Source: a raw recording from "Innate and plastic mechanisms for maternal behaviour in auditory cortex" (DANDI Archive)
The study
The authors image calcium in excitatory or inhibitory neurons of the auditory cortex of female mice while playing pure tones, recorded pup distress calls, or calls morphed to be faster or slower. They ask how much cortical sensitivity to pup calls is innate and how pup experience and oxytocin shape it.

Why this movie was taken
It is one of many recordings made so that responses can be compared between animals, sounds and stages of experience. This C57BL/6 virgin female was co-housed with a mother and litter while slowed pup calls were played, and imaged after she had begun to retrieve pups. Prototypical calls (those with the most common interval between syllables) were played; 71b, j6a and 61f in the label are listed as prototypes. Sound times are not stored. In vivo two-photon imaging; one grey panel shows a calcium indicator (type not recorded) in excitatory neurons, brighter as calcium rises with firing. The clip is raw frames 219-452 of 1220, about 0.26 s apart, lasting 59.14 s; 0 s is the clip start, not a sound onset. Running mean of 3 frames (0.8 s), light smoothing, fixed contrast, gamma 0.7; no motion or bleaching correction. Scale not recorded; the picture may be rotated or mirrored. The clip was not chosen for its content and may be uneventful.

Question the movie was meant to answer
Do excitatory neurons in this field change in brightness during a session of prototypical pup calls, and if so which cells, when and for how long?

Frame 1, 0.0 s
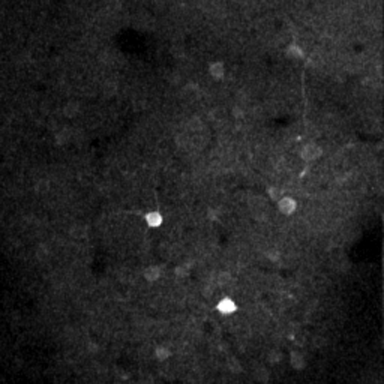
Excitatory neurons of a virgin female's auditory cortex carry a calcium indicator here, sparsely enough that single cell bodies stand out from a dim neuropil of fine dendrites and axons. When such a neuron fires, voltage-gated channels admit calcium, the indicator brightens within a fraction of a second, and the signal then fades over roughly a second or more as calcium is pumped out. Cortical sound responses are typically sparse and unreliable, so a pup call may recruit only a few of these cells. The recording asks which ones respond in a female that heard slowed calls during co-housing and now retrieves pups.

At the start most neurons look quiet, with dim somata barely above the neuropil. Several, including a moderately bright round cell, show a rim around a darker centre, as expected when the indicator is kept out of the nucleus. Two cells are far brighter: one with thin dendrites leaving its soma, and one saturated, pointed soma whose nucleus cannot be made out. One frame cannot separate firing from heavy expression or chronically high calcium, and further rises in the saturated cell would be hidden. A thin beaded process, probably a dendrite, runs near a dim soma; the dark gaps are probably blood vessels.

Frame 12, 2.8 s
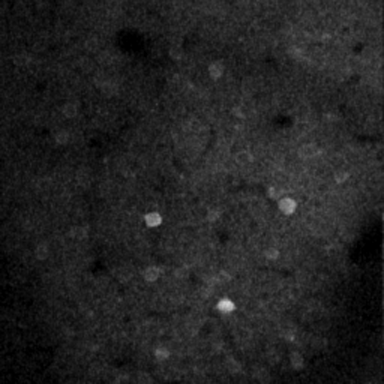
The two brightest neurons are probably coming down from firing that began before the clip, as calcium is pumped out and the indicator releases it. Both dim steadily over nearly 3 s, and the dendrites of one sink into the neuropil. The pointed soma drops out of saturation, so its later rises can now be read. The round neuron stays about as bright, which argues against general bleaching or a fall in illumination.

Thin processes also light up briefly: the beaded one is gone by 0.5 s, others appear near the upper dim soma at about 1.0-1.5 s, and one beside a lower soma peaks around 1.5-1.8 s. These could be local dendritic or axonal calcium signals without clear somatic firing. A small shift in depth could also contribute, since some vessel gaps and faint rimmed somata change their outlines. No soma shows a convincing new rise, so no call response can be assigned.

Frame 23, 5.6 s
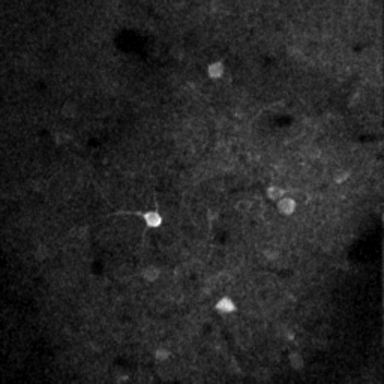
Two excitatory neurons fire in turn, about a second apart. The upper, previously dim neuron brightens from about 4.1 s, peaks near 4.6 s with a short process lit beside its soma, and is fading by 5.1 s, as expected from a brief burst followed by calcium clearance. The neuron whose dendrites had faded then rises sharply between 5.1 and 5.6 s, and its dendrites reappear. Spikes spreading back from the soma probably open calcium channels there, and this second rise supports reading its earlier brightness as firing.

At 5.6 s the small cell touching the round neuron also brightens, and faint processes emerge in the neuropil. This may be shared activity, but somata elsewhere dim or change outline, so a depth shift could contribute. The round neuron itself shows no rise.

A small spot near the lower dim somata flares and peaks around 3.8 s, perhaps a dendritic signal. The staggered timing fits separate activations, but without sound times they could be spontaneous.

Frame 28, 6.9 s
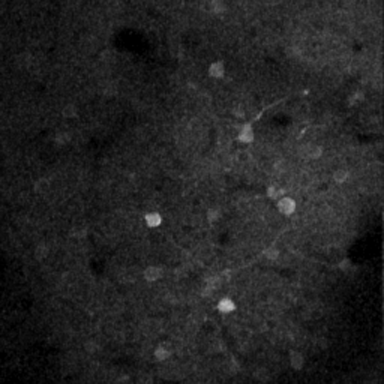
A whole group of excitatory neurons fires within about half a second. The neuron beside the small vessel gap emerges there: the faint process seen at 5.6 s proves to be its main dendrite, with the soma joining at 5.9 s and peaking around 6.4-6.7 s. By 6.9 s the dendrite is fading while the soma stays bright. The dendrite leads by less than one frame, so faster filling of thin branches by back-travelling spikes would suffice; dendritic input before somatic firing is also possible.

The small cell touching the round neuron roughly triples in brightness, peaking near 6.1 s. A rimmed soma beyond it, a triangular soma near the field edge and a soma at the top edge also rise between about 5.7 and 6.4 s, just after the earlier neuron's burst. The surrounding neuropil brightens too, by nearly a fifth, as expected if many fine dendrites and axons carry calcium at once. Quiet rimmed somata and the larger round neuron do not brighten, so a depth shift explains little of this. Shared drive is likely; it could be a call or spontaneous population activity, since no sound times are stored.

The earlier-firing neuron loses its dendritic signal by 6.7 s, its soma clearing more slowly.

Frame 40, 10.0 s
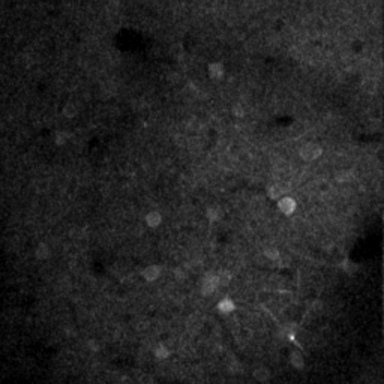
Another excitatory neuron fires while the earlier ones recover. The blurred cell next to the pointed soma lights up with two long dendrites by 7.4 s. Both dendrites are nearly gone by 8.4 s, while the cell body's glow lingers past 9 s, again fitting faster calcium clearance in thin processes. One dendrite reaches toward the neuron that fired at 5.6 s, but that neuron dims throughout, so both branches probably belong to the newly active cell. Its body probably lies partly out of the focal plane.

The neuron beside the vessel gap fades by 7.9 s, and the one that fired at 5.6 s falls until its rim and dark nucleus show.

From 9.5 s a separate arbor activates near a dim lower soma. The small bright spot at its centre by 10.0 s lies where several thin processes converge, and it is the same place that flared near 1.7 and 3.8 s. It is probably a dendritic trunk crossing the plane where it branches, so one unidentified cell has now been active three times. After the grouped firing near 6 s, these later activations are staggered and could be spontaneous or sound-driven.

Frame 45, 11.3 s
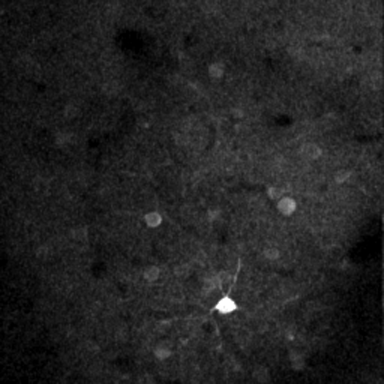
The pointed excitatory neuron fires strongly, its first clear new event since the clip's opening decay, which supports reading that early brightness as firing. Its soma starts to brighten around 10.8 s, climbs steeply and saturates by 11.3 s, so the true peak is hidden. Two dendrites diverging from its tip and others from its base emerge during the rise. Calcium rising in several branches with the soma suggests a burst of spikes travelling back into the dendrites. Unlike the neuron by the vessel gap, this cell shows no clear dendritic lead. Its blurred neighbour does not rise with it.

At 11.3 s the smaller round neuron, probably the one that fired at 5.6 s, also brightens around a darker nucleus. The near-coincidence could mean shared drive, perhaps a call, or chance.

Meanwhile the separate arbor clears: its thin branches fade by about 10.5 s, while the bright spot lasts longer, as a thicker trunk would. The larger round neuron stays nearly steady.

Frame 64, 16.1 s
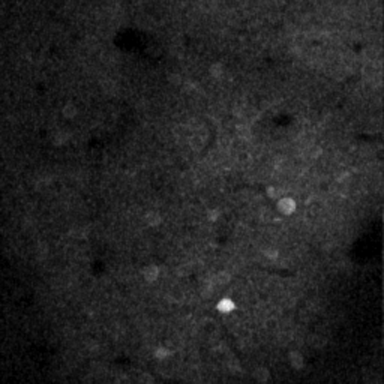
The pointed excitatory neuron and the smaller round one stop their strong firing and clear calcium at different rates. The pointed cell's dendrites are still lit at 12.0 s but nearly gone by 12.8 s, whereas its soma stays partly saturated until about 15.4 s and is still bright at 16.1 s. A large burst probably loaded the soma with calcium that its pumps and the indicator release only slowly. Further weak firing could hide under saturation, but without renewed dendritic signal a second strong burst is unlikely.

The smaller round neuron is brightest around 11.3-12.0 s, falls sharply by 12.8 s and approaches the neuropil by about 14.6 s, which fits a smaller calcium load. The two rises therefore overlapped, but shared drive remains unproven.

No other soma clearly fires during this recovery. At 16.1 s, however, the main dendrite beside the small vessel gap just becomes visible and its soma begins to rise, so that neuron may be starting to fire again. A short process beside the steady larger round neuron also appears, perhaps a local dendritic or axonal signal.

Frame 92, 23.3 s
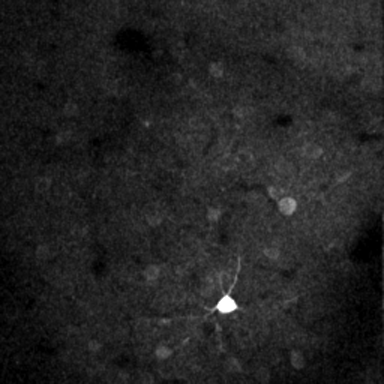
The neuron beside the small vessel gap completes a second burst, and the pointed excitatory neuron then fires twice. The vessel-gap cell's dendrite and soma are both clearly lit at 16.6-17.2 s and the dendrite is nearly gone by 17.7 s; the soma reaches about two thirds of its 6.7 s peak. It starts about 10.2 s after its first burst. The rimmed soma that joined it near 6 s rises only slightly, so the group is not fully recruited again.

Around 18.4 s the pointed soma brightens back to saturation with only faint dendrites, then dims by 19.7 s, as expected from a few spikes. It creeps up again over 20.5-22.3 s, perhaps from further weak firing. By 23.3 s it saturates and dendrites light up from its tip and base, some reaching far into the neuropil. Signal in so many branches suggests a larger burst whose spikes travelled back into the dendrites. The blurred neighbour stays dim, so this activity is not simply shared by adjacent cells.

The upper neuron that fired at 4.6 s also brightens modestly near 18.4 s and then fades; shared drive is possible but unproven. A tiny spot flares near 19.5 s without a visible soma, perhaps a dendrite crossing the plane. The larger round neuron remains steady.

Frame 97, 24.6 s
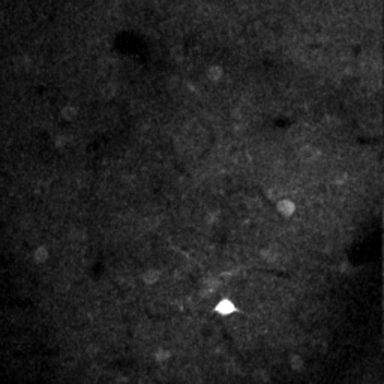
The pointed excitatory neuron is coming off its strong burst. Its basal dendrites are brightest around 23.3-23.6 s and nearly gone by 24.1 s, and the two from its tip follow by 24.6 s, while the soma stays saturated. This repeats the earlier pattern of thin branches clearing before a heavily loaded soma. The imaging plane probably also shifts in depth, however: the soma loses its pointed tip, dim cells elsewhere become clearer and others fade, and a dark vessel-like streak appears. Part of the dendritic loss may therefore be branches leaving focus, so its timing is not a clean clearance rate.

The blurred neighbour may be starting to fire again. Its patchy glow strengthens and thin processes appear around it at 24.6 s, much as in its activation near 7.4 s, but the depth shift could also reveal them. The larger round neuron remains nearly steady, and no other soma clearly fires.

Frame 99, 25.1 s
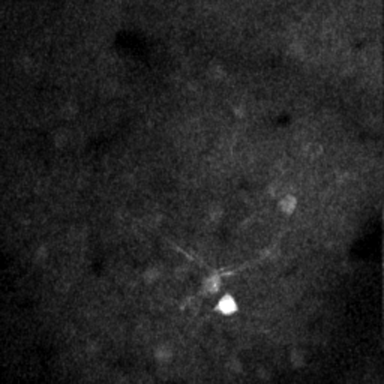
The blurred excitatory neuron beside the pointed cell fires again, confirming the rise suspected at 24.6 s. Its two long dendrites light up along most of their visible length by 24.8 s, while its soma is only modestly brighter. By 25.1 s the soma stands out more clearly and the dendrites have stopped brightening. The same two branches lit near 7.4 s, and both again converge on this soma, which strengthens their assignment to this cell. Back-travelling spikes filling thin branches faster than the soma would fit this order, but the lead is only about one frame.

The depth is probably shifting back too: the pointed soma regains its tip while several dim somata elsewhere fade. Refocusing may therefore sharpen the new signal, though a coordinated rise in both branches and soma favours real firing.

The pointed neuron stays saturated without its own dendrites relighting. The neighbours thus fire over a second apart, which could be sequential recruitment or chance. The larger round neuron shows no rise.

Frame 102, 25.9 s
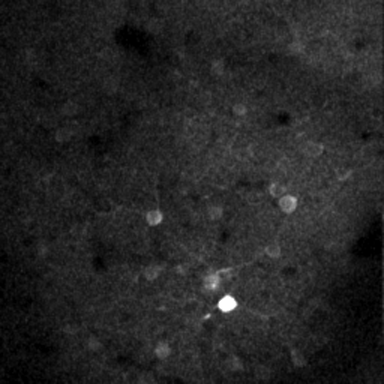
The smaller round excitatory neuron fires again, just beyond the far end of the blurred cell's fading dendrite; its position matches the cell active near 6 and 11 s. Its soma is barely visible at 25.1 s, then brightens over each of the next three frames. By 25.9 s it shows a bright rim with a slightly darker centre, and thin processes leave it. Calcium rising in soma and processes together suggests a burst.

The imaging plane is also shifting in depth, since several quiet cells gain clear rims without brightening much and the pointed soma loses its corners. Focus therefore probably adds to the neuron's rise, though its gain is far larger than that of the quiet dim cells.

The blurred neuron starts to recover: one dendrite is nearly gone by 25.9 s, the other persists mainly near the soma, and the soma stays lit. The pointed neuron remains saturated. A bright spot on a thin process at its base, and a faint branch opposite, are probably still-loaded neurites entering focus, though renewed firing cannot be excluded.

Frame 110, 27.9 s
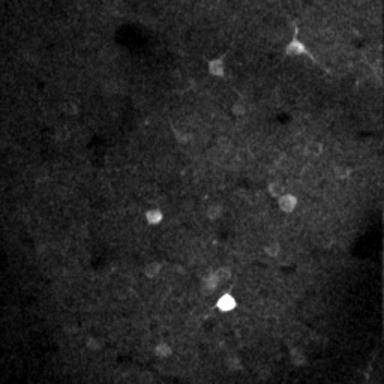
Two excitatory neurons in the upper field start firing almost together, the tightest pairing so far. A triangular soma, only a faint glow until 27.1 s, lights with its dendrites by 27.6 s and is brighter still at 27.9 s. A squarer neuron nearby, the upper cell that fired near 4.6 and 18.4 s, rises from barely visible to clear over the same frames. A dim soma with one process also emerges lower down, and neurites appear near the field edge. This may be shared drive, perhaps a call, but there are no sound times to test it. The plane is still shifted in depth and may alter the faint signals, yet the dim round neuron nearby stays unchanged, favouring firing in the main pair.

The pointed neuron probably fires again beneath its saturation: around 26.6-27.4 s its long basal dendrite relights almost as brightly as at 23.5 s, and thin branches reappear at its tip. Refocusing could add to this.

The smaller round neuron climbs further, to a peak around 27.4-27.9 s, while its process fades, suggesting more firing after 25.9 s. The blurred neuron loses its dendrite, and a rimmed outline now visible beside it may be a second cell. The larger round neuron stays nearly steady.

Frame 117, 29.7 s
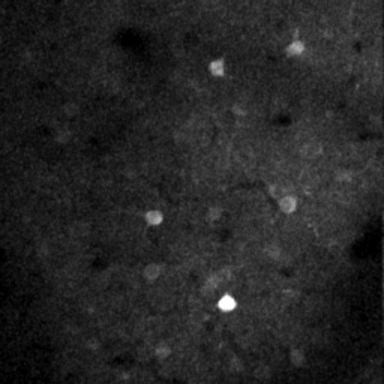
The paired upper neurons complete a burst and begin clearing calcium together, which confirms firing in both. The squarer cell climbs to its peak around 28.2-28.4 s, with several long dendrites lit. One runs toward the dim round neuron, so the short process seen there at 27.9 s probably belongs to the squarer cell. The triangular neuron is brightest over about 28.2-28.7 s. Its dendrite stays lit, partly beaded, until about 29.2 s and is nearly gone by 29.7 s, whereas the squarer cell's long branches have mostly faded by 28.7 s. Both somata remain bright, again fitting slower clearance from larger volumes. Their overlapping rises and decays are consistent with shared drive, but chance remains possible.

The smaller round neuron slowly dims, and the blurred one sinks further. The pointed soma stays saturated while its remaining neurites fade, so its decay remains hidden. Short processes near the steady larger round neuron at 29.7 s may be local signals or a depth shift.

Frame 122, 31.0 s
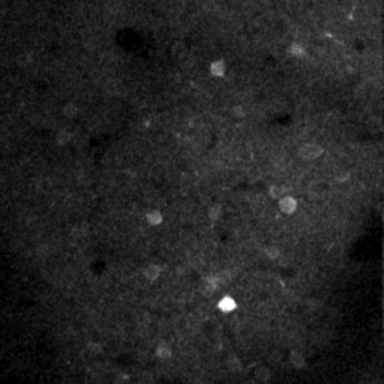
The paired upper neurons keep clearing calcium without a second burst. The squarer cell dims slowly and keeps its sharp corners, while the triangular one falls further and blurs. A depth shift probably adds to that difference, since a quiet oval neuron below them gains a clear rim over the same second. The smaller round neuron also keeps fading. The short processes near the larger round neuron are gone by about 30.5 s, and that soma stays nearly steady.

The blurred neuron's patchy soma and a short process beside it strengthen modestly around 30.2-30.7 s, then weaken. Without its long dendrites relighting, this is at most weak firing, and refocusing could explain it.

At 31.0 s neurites beyond the triangular neuron light abruptly, with bright spots along thin branches. That soma is still dimming, so they probably belong to another cell outside the plane or field. The pointed soma remains saturated, hiding its decay.

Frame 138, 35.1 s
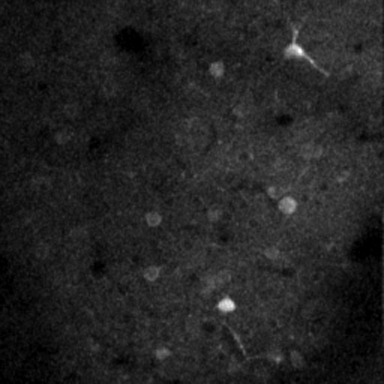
The triangular excitatory neuron fires again, this time without its earlier partner. Its soma sinks almost to neuropil level by 33.8 s; a faint dendrite then appears at 34.3 s, and by 35.1 s the soma and two diverging dendrites are bright, brightest where one dendrite leaves the soma. This fits a burst whose spikes travel back into the branches.

The squarer neuron probably fired separately before this: its soma rebrightens by about half between 31.0 and 32.0 s without clear dendrites, while the plane is stable, then fades throughout the triangular cell's burst. The pair's shared timing near 28 s therefore does not reflect obligatory coupling. Neurites beyond the triangular neuron are brightest near 31.5 s and fade by 33.0 s.

The pointed soma drops below saturation by about 33.8 s, some 10 s after its large burst, then rises again modestly to 34.6 s, probably a few spikes. A neurite below it lights at 34.6-35.1 s and meets another process leading to a bright spot. The small somatic rise just before leaves open whether this branch is its own or another cell's. The smaller round neuron recovers to a dim rim, with a slight rise near 34.6 s, while the larger one stays steady.

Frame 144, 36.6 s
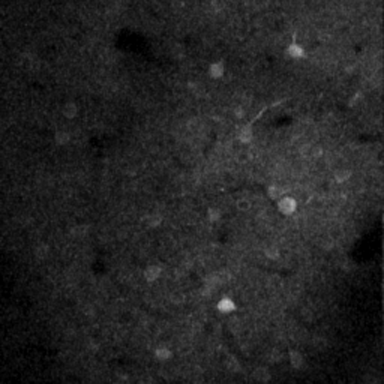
The neuron beside the small vessel gap probably begins to fire again. Its curved main dendrite, barely hinted at by 36.4 s, is clearly lit by 36.6 s while the soma is only just emerging. The same order appeared near 5.6-5.9 s, so a small dendritic lead may be a repeatable feature of the cell, either faster filling of a thin branch by back-travelling spikes or dendritic input before somatic firing. The triangular soma near the field edge that joined it near 6 s also appears, and the surrounding neuropil brightens, so the firing is probably shared again. Quiet cells and the larger round neuron do not brighten with them.

The triangular neuron in the upper field recovers from its burst. One dendrite darkens from its far end toward the soma over about 1 s, as expected if thinner distal parts clear first; the other persists faintly, and the soma dims more slowly.

The neurites below the pointed neuron vanish by about 35.8 s while its soma also dims, so their source stays unclear. The larger round neuron stays steady.

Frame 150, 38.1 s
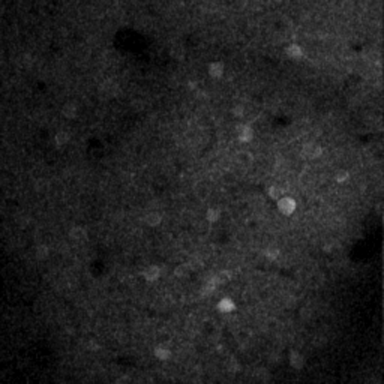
The neuron beside the small vessel gap completes a third burst, confirming the firing suspected at 36.6 s. Its soma brightens sharply by 36.9 s, and dendrite and soma are both brightest around 36.9-37.4 s. A fainter process emerges from the opposite side of the soma, so calcium rises on both sides of the cell, as back-travelling spikes would produce. The dendrite then fades, its far part first, and is nearly gone by 38.1 s while the soma remains modestly lit. Dendrite-first clearance thus repeats clearly, but the dendritic lead at onset is only about 0.1 s, within the three-frame averaging.

The cell does not fire alone. The triangular soma near the field edge peaks at 36.9 s, the rimmed soma that joined near 6 s rises faintly, and the neuropil around them brightens by roughly a sixth and clears by 38.1 s. The steady larger round neuron and quiet rimmed somata do not rise, so this is probably shared activity rather than a depth shift. It could be a call response or a spontaneous population event.

The other neurons mostly recover: the triangular cell in the upper field loses its last dendrite and dims further, and the pointed soma also declines, still bright.

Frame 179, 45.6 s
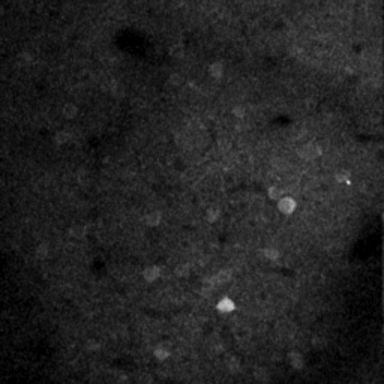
The smaller round excitatory neuron fires briefly, and the pointed neuron resumes firing. The smaller round cell is barely visible at 39.4 s. By 40.7 s it has a sharp bright ring around a dark nucleus and thin lit processes; these are gone by 42.0 s while the soma fades more slowly, again fitting faster clearance in thin branches. The pointed soma dims through 39.4 s, brightens by 40.7 s, relaxes by 43.0 s and rises again by 44.3 s. Without its long dendrites relighting strongly, these look like weaker firing, as near 18 s. Overlap at 40.7 s could reflect shared drive, but the second pointed rise occurs without the smaller round cell.

Beyond the steady larger round neuron, a spot and a short process light at 40.7 s, and a different, intense spot sits beside a dim soma, peaking near 45.3 s. That soma barely changes, so the spots may be neurites of other cells crossing the plane or local dendritic signals. The triangular neuron and the one by the vessel gap finish recovering.

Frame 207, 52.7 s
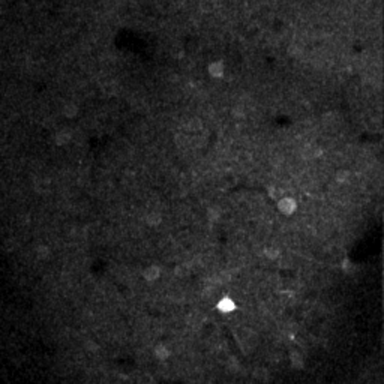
The neuron beside the small vessel gap fires for a fourth time, together with the rimmed soma that joined it near 6 s. The rimmed cell brightens strongly around its dark nucleus by 47.1 s; somata at the top and field edge rise less, and the neuropil brightens. The vessel-gap cell's dendrite is already fading at 47.9 s, when the soma is brighter. Its bursts began near 5.9, 16.1, 36.4 and 46.6 s, gaps of about 10, 20 and 10 s. Such regularity would fit a repeating sound, but three gaps are few and no sound times are stored.

The rimmed soma rises again near 50.2 s, at about half that strength. A short curved process between it and the larger round neuron lights weakly at 46.9 s and intensely at 50.4 s, matching both rises, although no link is visible.

The pointed neuron rises weakly at 47.6 s, then fires another strong burst: by 51.5 s its soma saturates, with two dendrites lit from its tip and others from its base. The dendrites are nearly gone by 52.7 s while the soma stays saturated. The upper, squarer neuron brightens modestly, peaking near 52.2 s. Beside the large dark gap, a soma and one long dendrite light by 52.2 s, and scattered neurites nearby follow at 52.7 s.

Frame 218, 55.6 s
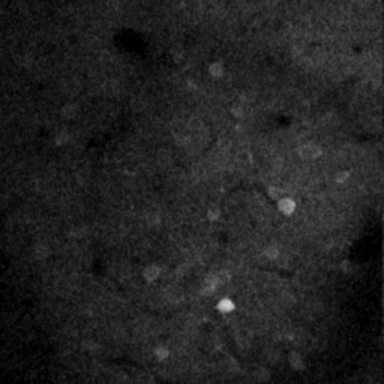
The blurred excitatory neuron beside the pointed cell fires a third time. By 53.3 s its two long dendrites are lit again, one beaded with a bright spot far from the soma, while the patchy soma brightens more gradually through 53.8 s. Both branches are nearly gone by 54.3 s, yet the soma still glows at 55.6 s, again fitting faster clearance in thin branches. It follows the pointed cell's burst by about 2 s, as it did near 25 s, but it fired alone near 7.4 s and did not visibly follow the 11 s burst, so a reliable sequence is unproven.

The pointed soma falls below saturation by about 55.0-55.6 s, roughly 4 s after its burst. Similar recovery followed the 11 s burst, so the 10 s of saturation after 23 s probably included hidden firing, rather than slow clearance alone.

The bright spot near the lower dim somata, with a thin neurite, peaks around 53.3-53.8 s and fades. It lies where the arbor activated near 1.7, 3.8 and 10 s, so the same unidentified cell is probably active again. The branch below the pointed neuron lights with it. The neuron beside the large dark gap dims slowly. The larger round neuron stays steady.

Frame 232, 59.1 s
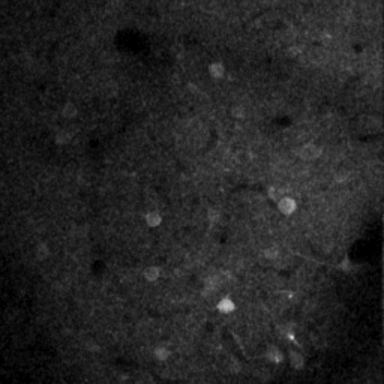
Activity passes among several sparse sources as the clip ends. The upper, squarer neuron fires, peaking around 56.8-57.3 s and then fading; neurites beyond the triangular soma light slightly earlier, but no visible link joins them. The smaller round neuron rises by 56.8 s, peaks near 57.9 s and is clearing by 59.1 s.

Near the dim lower somata, long thin branches and bright spots light by 57.9-58.6 s, including the arbor spot seen near 10 and 53 s. The branch below the pointed neuron then fades while the spots persist, as expected if thicker trunks clear more slowly. Its path matches the neurite lit near 35 s. The pointed soma rises weakly around 57.1 s but is already dimming when the branch lights, and the branch was also lit at 53 s while that soma only fell. Another cell is therefore the likelier source, perhaps the patchy lower soma now lit beside one spot.

At 59.1 s the neuron beside the large dark gap lights again with the long dendrite it showed near 52 s, probably the start of renewed firing. The blurred cell recovers, and the larger round one stays steady. Excitatory cells here therefore do change brightness, in brief bursts that are mostly staggered but sometimes grouped, and without sound times none can be called a pup-call response.

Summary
Sparse excitatory neurons of auditory cortex fire in brief bursts, mostly staggered but sometimes grouped. Spikes admit calcium, the indicator brightens the soma and often its dendrites, and clearance then dims thin branches within about a second and somata more slowly. The pointed neuron was the most active: after decaying from probable earlier firing, it burst strongly near 11, 23 and 51 s, probably again near 27 s under saturation, with weaker rises near 18, 35, 41, 44, 48 and 57 s. Its blurred neighbour fired near 7, 25 and 53 s, and the neuron beside the small vessel gap near 6, 17, 37 and 47 s. The smaller round neuron rose near 5.6, 11, 26-27, 41 and 58 s. The upper, squarer neuron fired near 4.6, 18, 28, 52 and 57 s, and probably near 32 s. A triangular neuron fired with it near 28 s but alone near 35 s. The larger round neuron stayed nearly steady. A depth shift altered faint signals mainly between about 25 and 30 s.

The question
The movie answers this partly. Some excitatory neurons do change brightness: the pointed cell is saturated with lit dendrites at 11.3 s, the blurred cell and the smaller round cell are lit at 25.9 s, the vessel-gap cell's dendrite and the triangular soma at 36.6 s, and a neuron by the large dark gap near 52 and 59 s. Dendritic signals mostly last about 1 s and somatic ones several seconds; the pointed soma stayed saturated for about 10 s after 23 s, probably because it kept firing. The larger round neuron serves as a steady comparison. Without sound times, however, no rise can be called a pup-call response, and saturation and depth shifts limit timing and cell counts.

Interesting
1. The vessel-gap neuron bursts with onsets near 5.9, 16.1, 36.4 and 46.6 s, gaps of about 10, 20 and 10 s. A rimmed soma and somata near the field edge join it clearly near 6 and 47 s, in part near 37 s and only faintly near 17 s, while the neuropil brightens. The grouping is fairly sure. The regular spacing would fit a repeated call, but three gaps are few, most other cells do not share it, and spontaneous population events are possible. Aligning all 1220 frames to the sound log would test it.

2. The blurred neuron fires about 2 s after strong bursts in its pointed neighbour near 23 and 51 s, but fires without it near 7 s and does not follow the 11 s burst. This could be shared circuit drive or chance; confidence is low. Cross-correlating all 1220 frames against shuffled data, then stimulating the pointed cell alone, would test it.

3. The larger round neuron is bright yet nearly steady, varying by about 5%, with no dark nucleus in its average image. A cell that looks like the same one is equally steady in two other recordings of this mouse, one of them before pup experience, so the steadiness is probably not caused by co-housing. It may be silent with heavy indicator expression, since conventional GCaMP indicators can accumulate in nuclei and disturb calcium channels [PMC5904127], or have chronically high calcium; the indicator here is not recorded, so the cause is a guess. Fluorescence lifetime, if the indicator allows, and direct stimulation could test it.

